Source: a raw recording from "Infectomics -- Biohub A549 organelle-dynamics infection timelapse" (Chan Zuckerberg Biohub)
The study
Live A549 human lung adenocarcinoma cells carrying fluorescent reporters are filmed on Mantis, a combined label-free and light-sheet fluorescence microscope. With this marker, three conditions were filmed, 81 fields each: uninfected (well B2), dengue virus at MOI 5 (B3) and Zika virus at MOI 5 (B4).

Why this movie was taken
It is one of the many Zika fields, made to build a collection on organelle and cell dynamics during infection; it was not chosen for what it shows and may be uneventful. Left panel: fluorescence, green = CAAX-mScarlet (plasma membrane), magenta = H2B-IFP (nucleus). Right panel: label-free phase of the same field, one plane. No channel reports which cells are infected. 11 frames, 120 min apart, from 5 to 25 h after infection (taking the archive's 'hours post perturbation' as the first frame); 0.260 µm per pixel. Fluorescence is a projection that may not span the cells' whole depth, shown at gamma 0.7 with fixed contrast; the brightest parts can saturate. Bleaching, drift and focus are uncorrected. Fields of one well can overlap, so they are not independent replicates.

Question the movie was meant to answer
Do the shape, membrane, nuclei, number or behaviour of cells in a Zika-exposed culture change between 5 and 25 h, and if so how and when?

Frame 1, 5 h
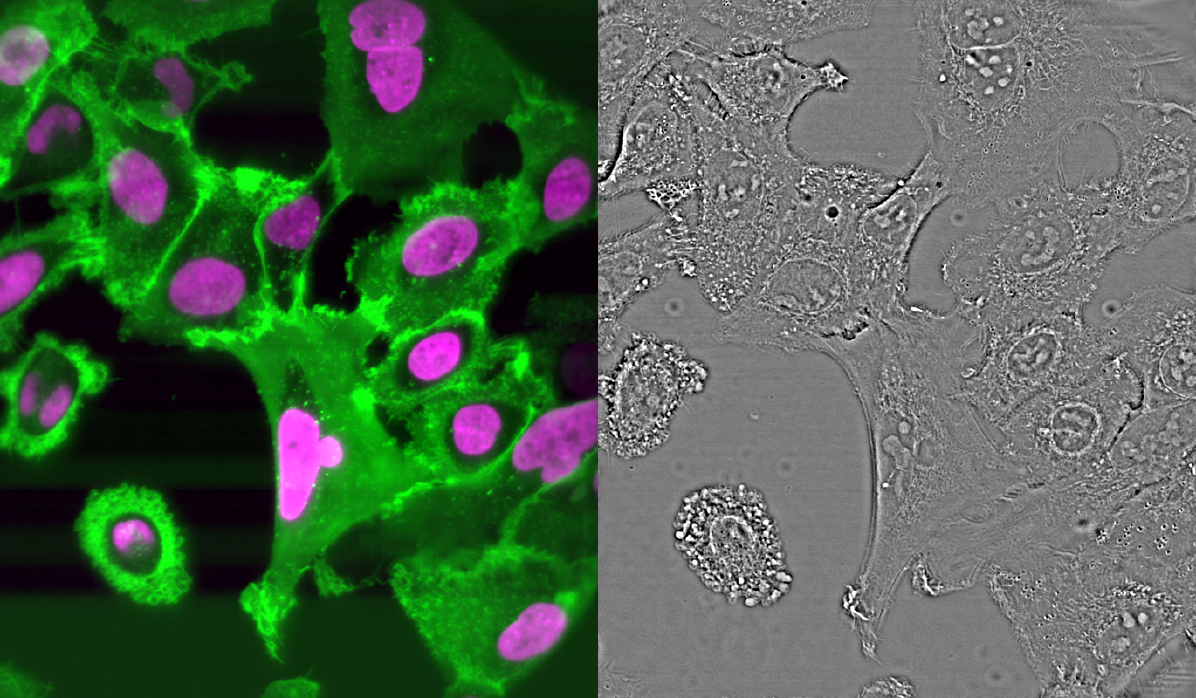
The system is a sparse layer of A549 lung epithelial cells, which spread, crawl, touch neighbours and divide. CAAX-mScarlet is lipid-anchored to the inner face of the plasma membrane and brightens where membrane folds or overlaps; H2B-IFP marks chromatin. In other work, Zika enters by endocytosis and replicates on remodelled ER beside the nucleus, with most progeny and cell damage appearing many hours later. The movie probes whether that hidden cycle alters cell form, nuclei or survival.

At 5 h, most cells are well attached and spread, with smooth oval nuclei, clear nucleoli in phase and ruffled free edges or thin contacts with neighbours. A large central cell holds a smooth concave edge between anchored ends, probably under actomyosin tension; its bright nucleus carries a rounded bud. Another large cell seems to contain two nuclei. Such irregularities are common in this cancer line and need not be viral.

Two isolated cells differ: they are compact, covered in membrane folds or small blebs, with a CAAX-poor zone around nuclei whose H2B is uneven. They could be stressed, dying or poorly spread, or their nuclei may lie partly outside the projection. No clear mitosis is visible, and no cell can be called infected.

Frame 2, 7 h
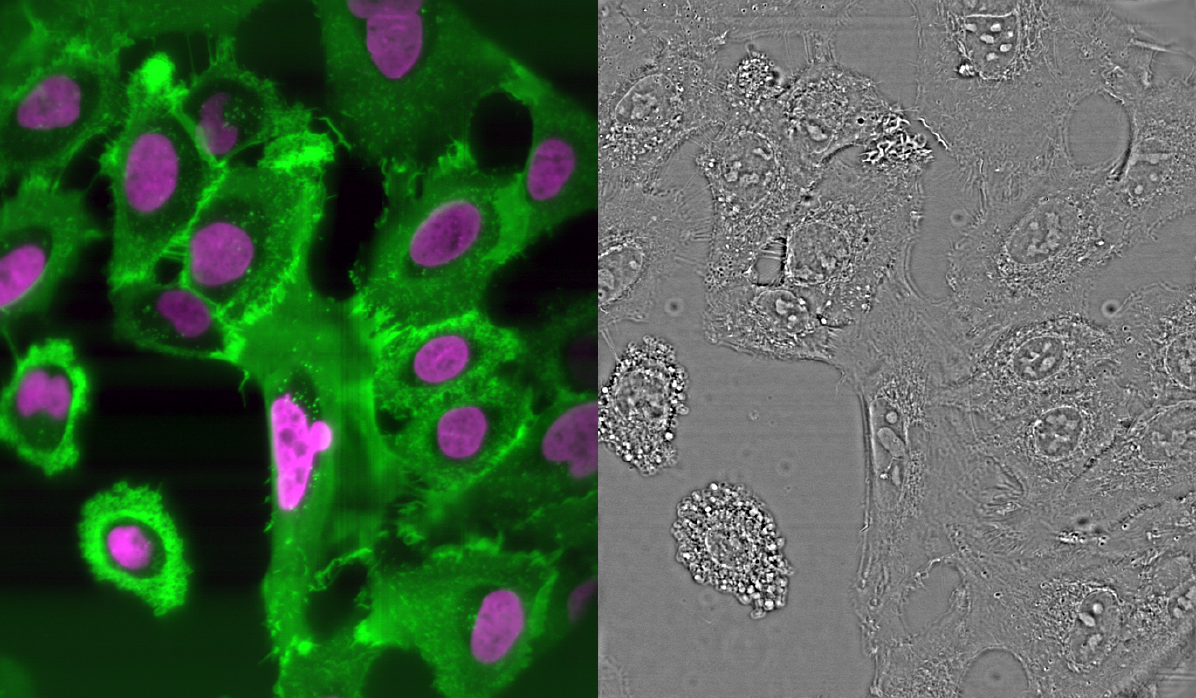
The epithelial cells are mainly migrating and exchanging neighbours, the normal behaviour of motile A549 cells. In the cluster above the large central cell, the small cell with weaker H2B apparently passes from one side of its larger neighbour to the other. That reading rests on matching nuclear size and brightness, since its path is lost in the 2 h gap. The larger neighbour now carries a dense, ruffled membrane stack, bright in CAAX and ridged in phase, probably actin-driven protrusion or folded retracting edge. Thin membrane strands span a new gap between cells, suggesting contacts stretched as they pulled apart.

The central cell lengthens its lower part and keeps its nuclear bud. H2B-poor holes now show in its nucleus, probably nucleoli; its H2B signal was saturated at 5 h, so they could have been there already and need not mean that the nucleus flattened.

Both compact cells stay attached and strongly folded, so rapid lysis is not occurring. One has two nuclear lobes lying closer together, perhaps through rotation rather than division. Nothing here singles out a Zika effect.

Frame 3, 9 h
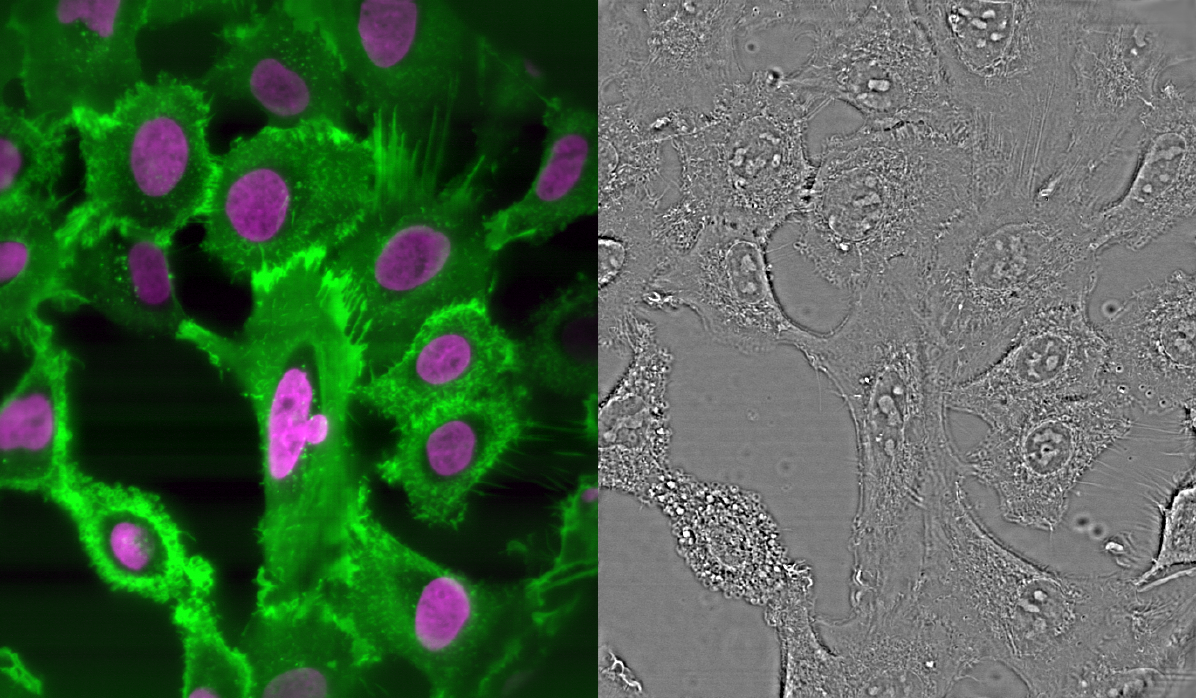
The two compact cells are now spreading and joining their neighbours, which weakens the earlier suggestion that they were dying. The one with the lobed nucleus has flattened against the cells above, and its lobes now look like a single notched nucleus. The other has drawn out at both ends into bridges to neighbouring cells, although its surface is still coarsely folded. Both therefore still have working adhesion and protrusion; slow spreading or recovery from stress is more likely than lysis.

The cluster above the central cell has loosened. The weak-H2B cell has moved away, opening a gap crossed by fine strands, and its larger neighbour has lost the dense membrane stack, so that fold was temporary. The central cell's upper margin now ends in CAAX-bright teeth, probably adhesive protrusions or membrane left at anchor points during retraction. Its nuclear bud persists, so it is a stable feature over these hours.

This remodelling fits ordinary A549 motility, with no clear Zika effect.

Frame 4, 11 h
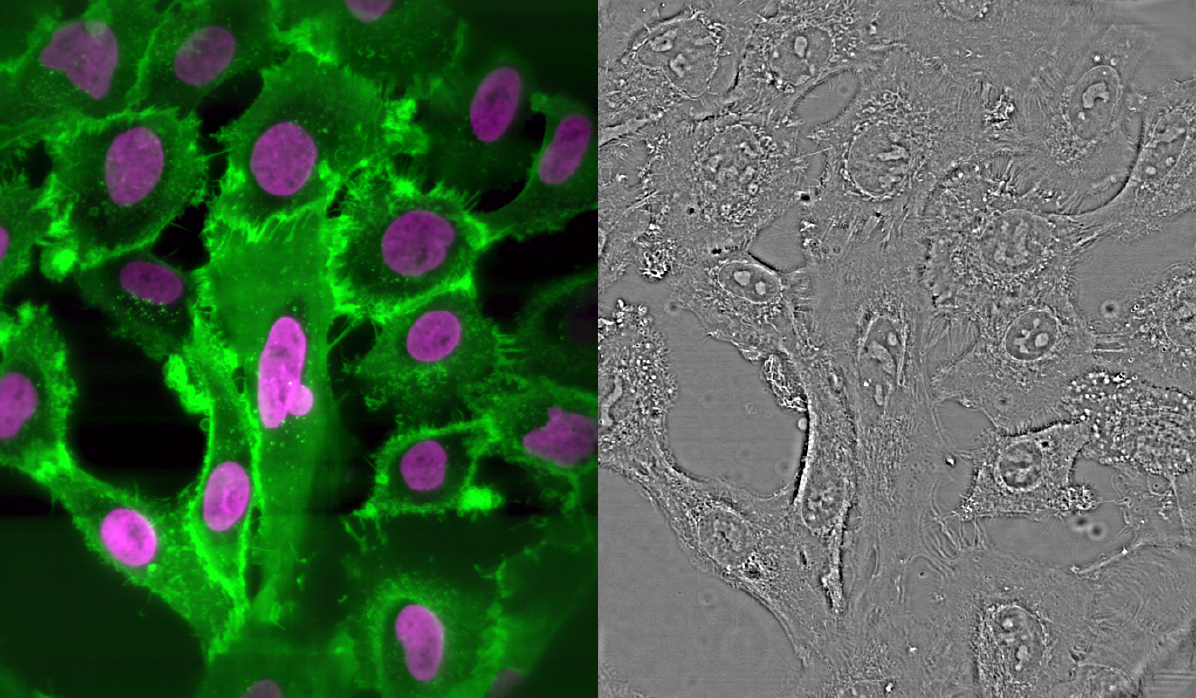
The layer is still rearranging by migration, and the remaining compact cell has completed its spreading. Its heavily folded surface has smoothed into a flat body joined to neighbours, and its H2B is now even, so the earlier patchiness probably came from a tall nucleus only partly sampled. This further weakens the idea that it was dying.

A spindle-shaped cell now lies along the central cell's flank. It probably crawled up from the lower edge, where a nucleus was just visible at 9 h; division of the compact cell is less likely, since both nuclei are full-sized and no mitosis was caught. The dense CAAX ruffle at its upper end fits a leading edge.

The central cell has extended up to the neighbour above and keeps its nuclear bud. On its other side, the paired cells have separated, the lower one contracting into an angular shape against a granular, folded cell with an irregular nucleus. That cell probably returned from the field's edge, where a large, notched nucleus of similar H2B brightness lay at 5 and 7 h. No death or distinctly viral change is visible.

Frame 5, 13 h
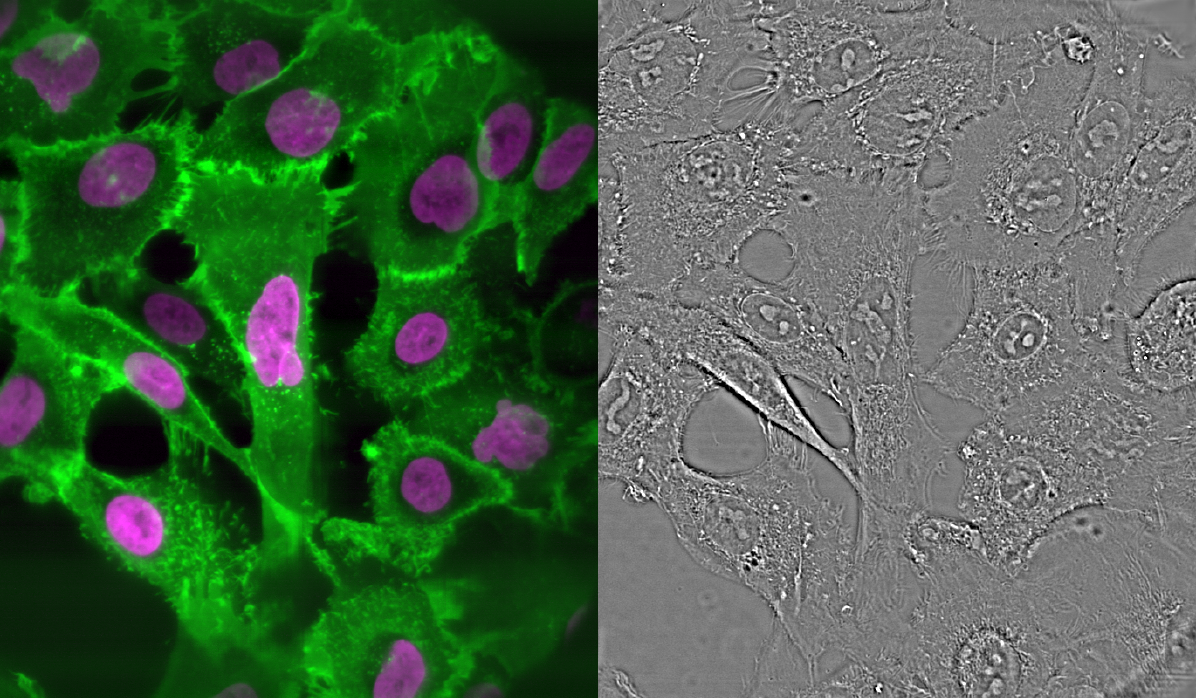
The cells are still migrating and pulling on one another, and the spindle-shaped cell makes the largest move. Its body and creased nucleus have crossed the open gap to join the cells on the far side, while a thin, phase-bright tail stays attached to the central cell. It probably advanced by front protrusion and actomyosin pulling faster than its rear adhesions released. The space it divides now has smooth, concave borders, as expected of cell edges under tension.

The central cell keeps its nuclear bud, now tucked beside the lower pole with CAAX signal in the cleft. The ruffled neighbour on its other flank has moved away and flattened, opening a gap.

The granular cell has closed onto the angular cell, which has spread again. Its nucleus now looks strongly lobed. Since it is probably the nucleus that was already notched at 5 h, an earlier faulty division or mechanical deformation is likelier than a new viral effect, though perinuclear viral remodelling cannot be tested here. Its cell remains spread, which argues against late apoptosis. A weakly labelled cell at the field's edge looks more compact in phase and deserves following.

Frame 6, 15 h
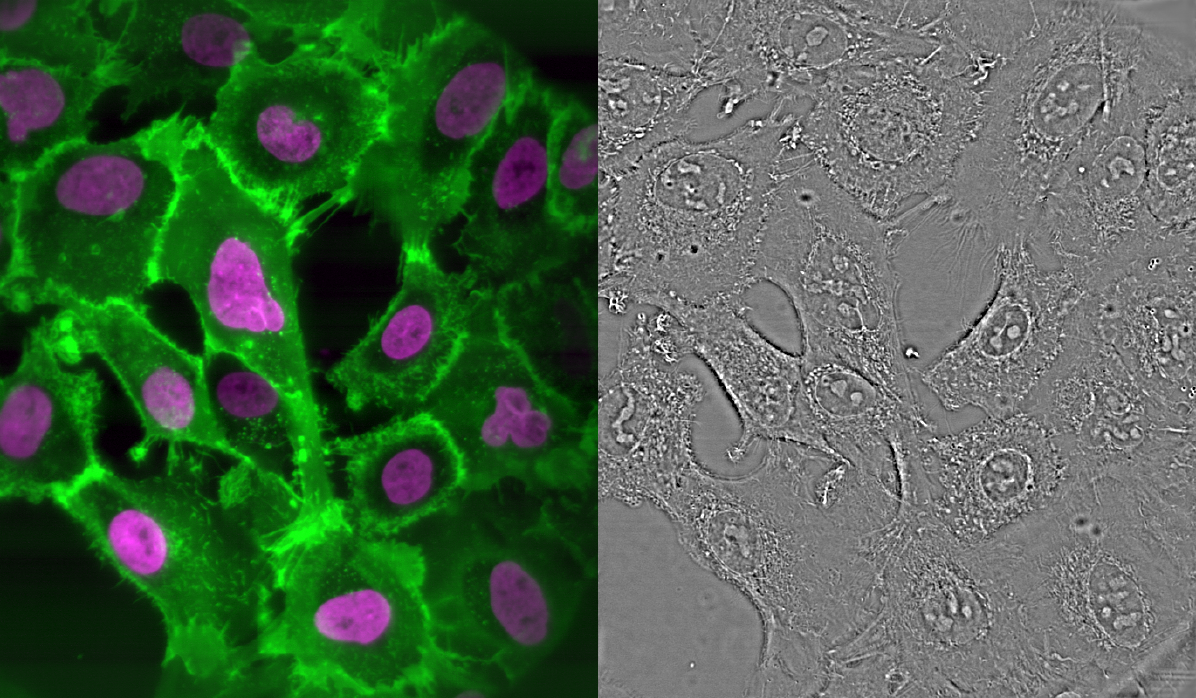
The cells keep migrating and closing some contacts while stretching others. The spindle-shaped cell has broadened and lost its long phase-bright tail, so its rear adhesions probably let go after 13 h and the cell body relaxed and respread. The weak-H2B cell has slid into the cleft between it and the central cell. Its CAAX-bright puncta lie ahead of the nucleus along that path, perhaps endosomal or Golgi-related membranes.

The central cell's lower part has thinned, ending in a dense stack of CAAX-rich folds where the cell below has pushed up against it. Its budded nucleus has shifted away from that end. The cell above it has a rounder outline and a notched, smaller-looking nucleus, and a gap has opened beside it; it may be contracting, but has not rounded up for mitosis.

The lobed nucleus is now cleft like a clover in a still-spread cell. The compact edge cell looks flatter in phase, which weakens concern about it dying. No death or clear Zika effect is visible.

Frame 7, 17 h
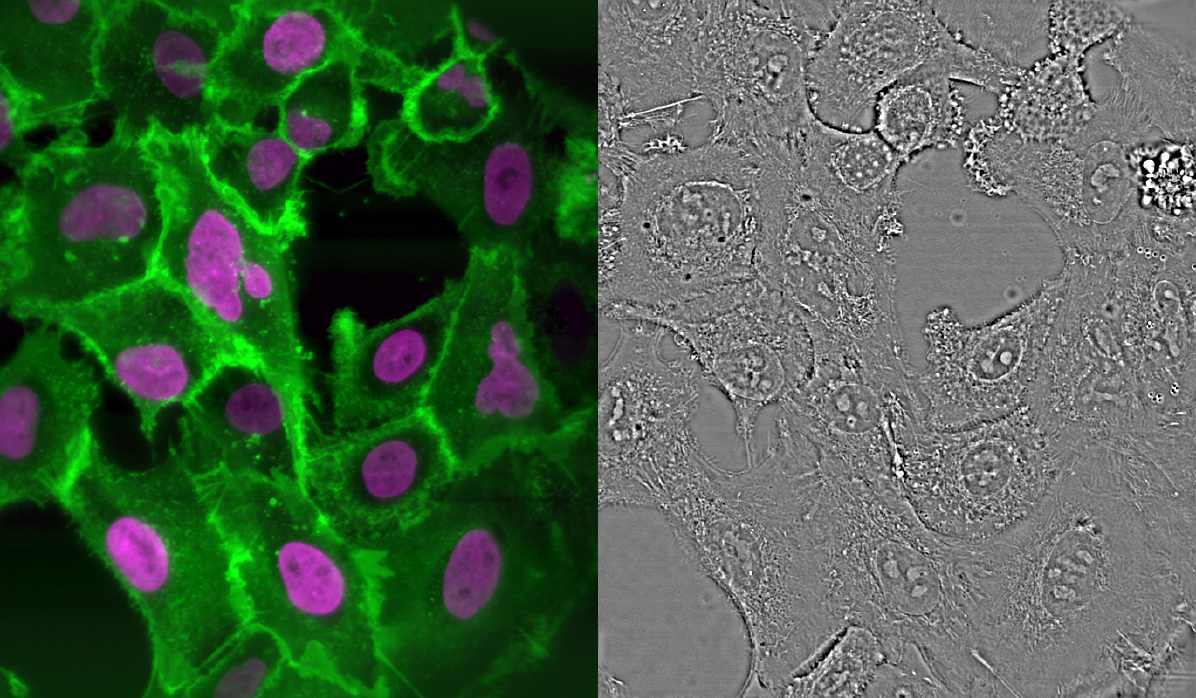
The cells above the central one have rearranged into a compact pair: two small nuclei now sit side by side in phase-ridged cells where the single notched nucleus lay. Two hours is enough for mitosis and nuclear re-formation, so a division is possible. However, the upper nucleus of the pair keeps a notch holding a CAAX-bright patch, as the 15 h nucleus did, so it may be that same cell, contracted, beside a newcomer. A larger neighbour with a bright oval nucleus and granular phase texture now lies just above; it could have entered the field or be the notched cell displaced.

The central cell's nuclear bud now stands apart from a narrower nucleus, with CAAX puncta in the cleft. It may be detaching as a micronucleus, though a thin bridge could remain. The clover nucleus has drawn out with its cell, supporting deformability.

Migration has closed the small gap on the central cell's flank and widened the opposite one, leaving fine membrane strands. Beyond it, a compact cell with an irregular nucleus may be contracting. At the field's edge a cell has probably died by apoptosis: the nucleus seen there at 15 h is gone, and two small H2B specks lie in CAAX-bright material under a refractile, blebbed body nearly 20 µm tall. It is cut by the edge, so this is not certain, and it cannot be assigned to Zika.

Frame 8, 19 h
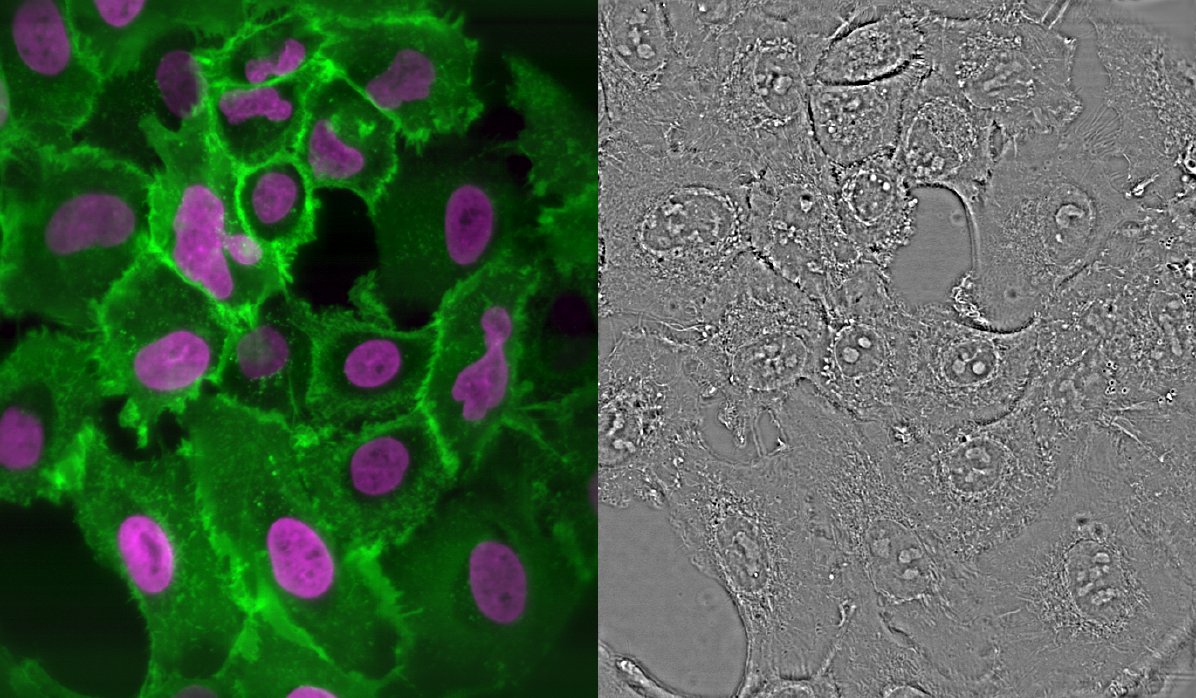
A division has probably occurred in the upper cluster. The larger neighbour's single oval nucleus is gone, and two cells with smaller, irregular nuclei now press together along a straight, CAAX-rich contact; their mother was probably that cell, although mitosis fell between frames and a newcomer remains possible. The compact pair seen at 17 h has spread apart. Its upper cell now has a crescent nucleus with CAAX-bright patches in the hollow, which continues the notch seen at 15 and 17 h, so whether that pair arose by division stays open.

The irregular-nucleus cell beyond them has spread a broad, ruffled edge, so its compactness was not death. At the field's edge the large blebbed body has gone, leaving a small refractile remnant and a CAAX sheet without a nucleus. This fits an apoptotic cell that detached or drifted out of view.

The central cell has retracted its lower arm, and its neighbours have spread into the gap. Its bud seems to keep a narrow H2B neck, weakening the idea of a detaching micronucleus. The clover nucleus has become waisted, again in a spread cell. No clear Zika effect is visible.

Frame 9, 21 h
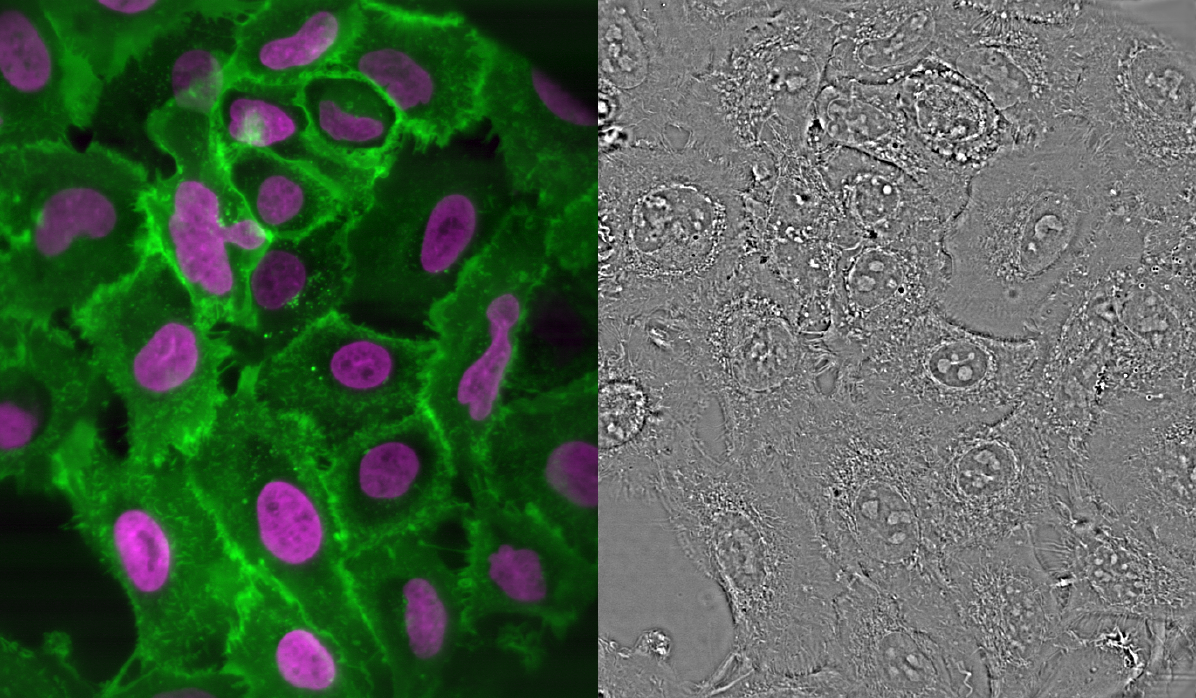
The layer is mainly closing a gap by cell spreading. The weak-H2B cell has moved up beside the central cell and, with the small round-nucleus cell, has spread against the large flat cell, so the open space has nearly gone. The weak-H2B cell's CAAX puncta still cluster beside its nucleus, fitting an endosomal or Golgi-related pool.

A visible H2B neck joins the central cell's bud to its nucleus, favouring a stable nuclear protrusion over a detaching micronucleus. In the upper cluster, the presumed daughters have moved apart with smoother nuclei, as expected after mitosis, while their neighbour is compact with a crescent nucleus.

At lower right, two smaller nuclei, one irregular, replace a large oval one. Their cells are separated by a CAAX ridge and small gaps, with a phase-bright dot at the narrow waist between them; a third division is possible, but so is displacement by newcomers.

The cell left of the central one has a deeper nuclear notch. In other work Zika replication vesicles gather on one side of the nucleus in most infected A549 cells by 24 h (PMC13288479), so a factory might press on it, but crowding or tension could too. New refractile material near the lower edge may be debris or a dying cell.

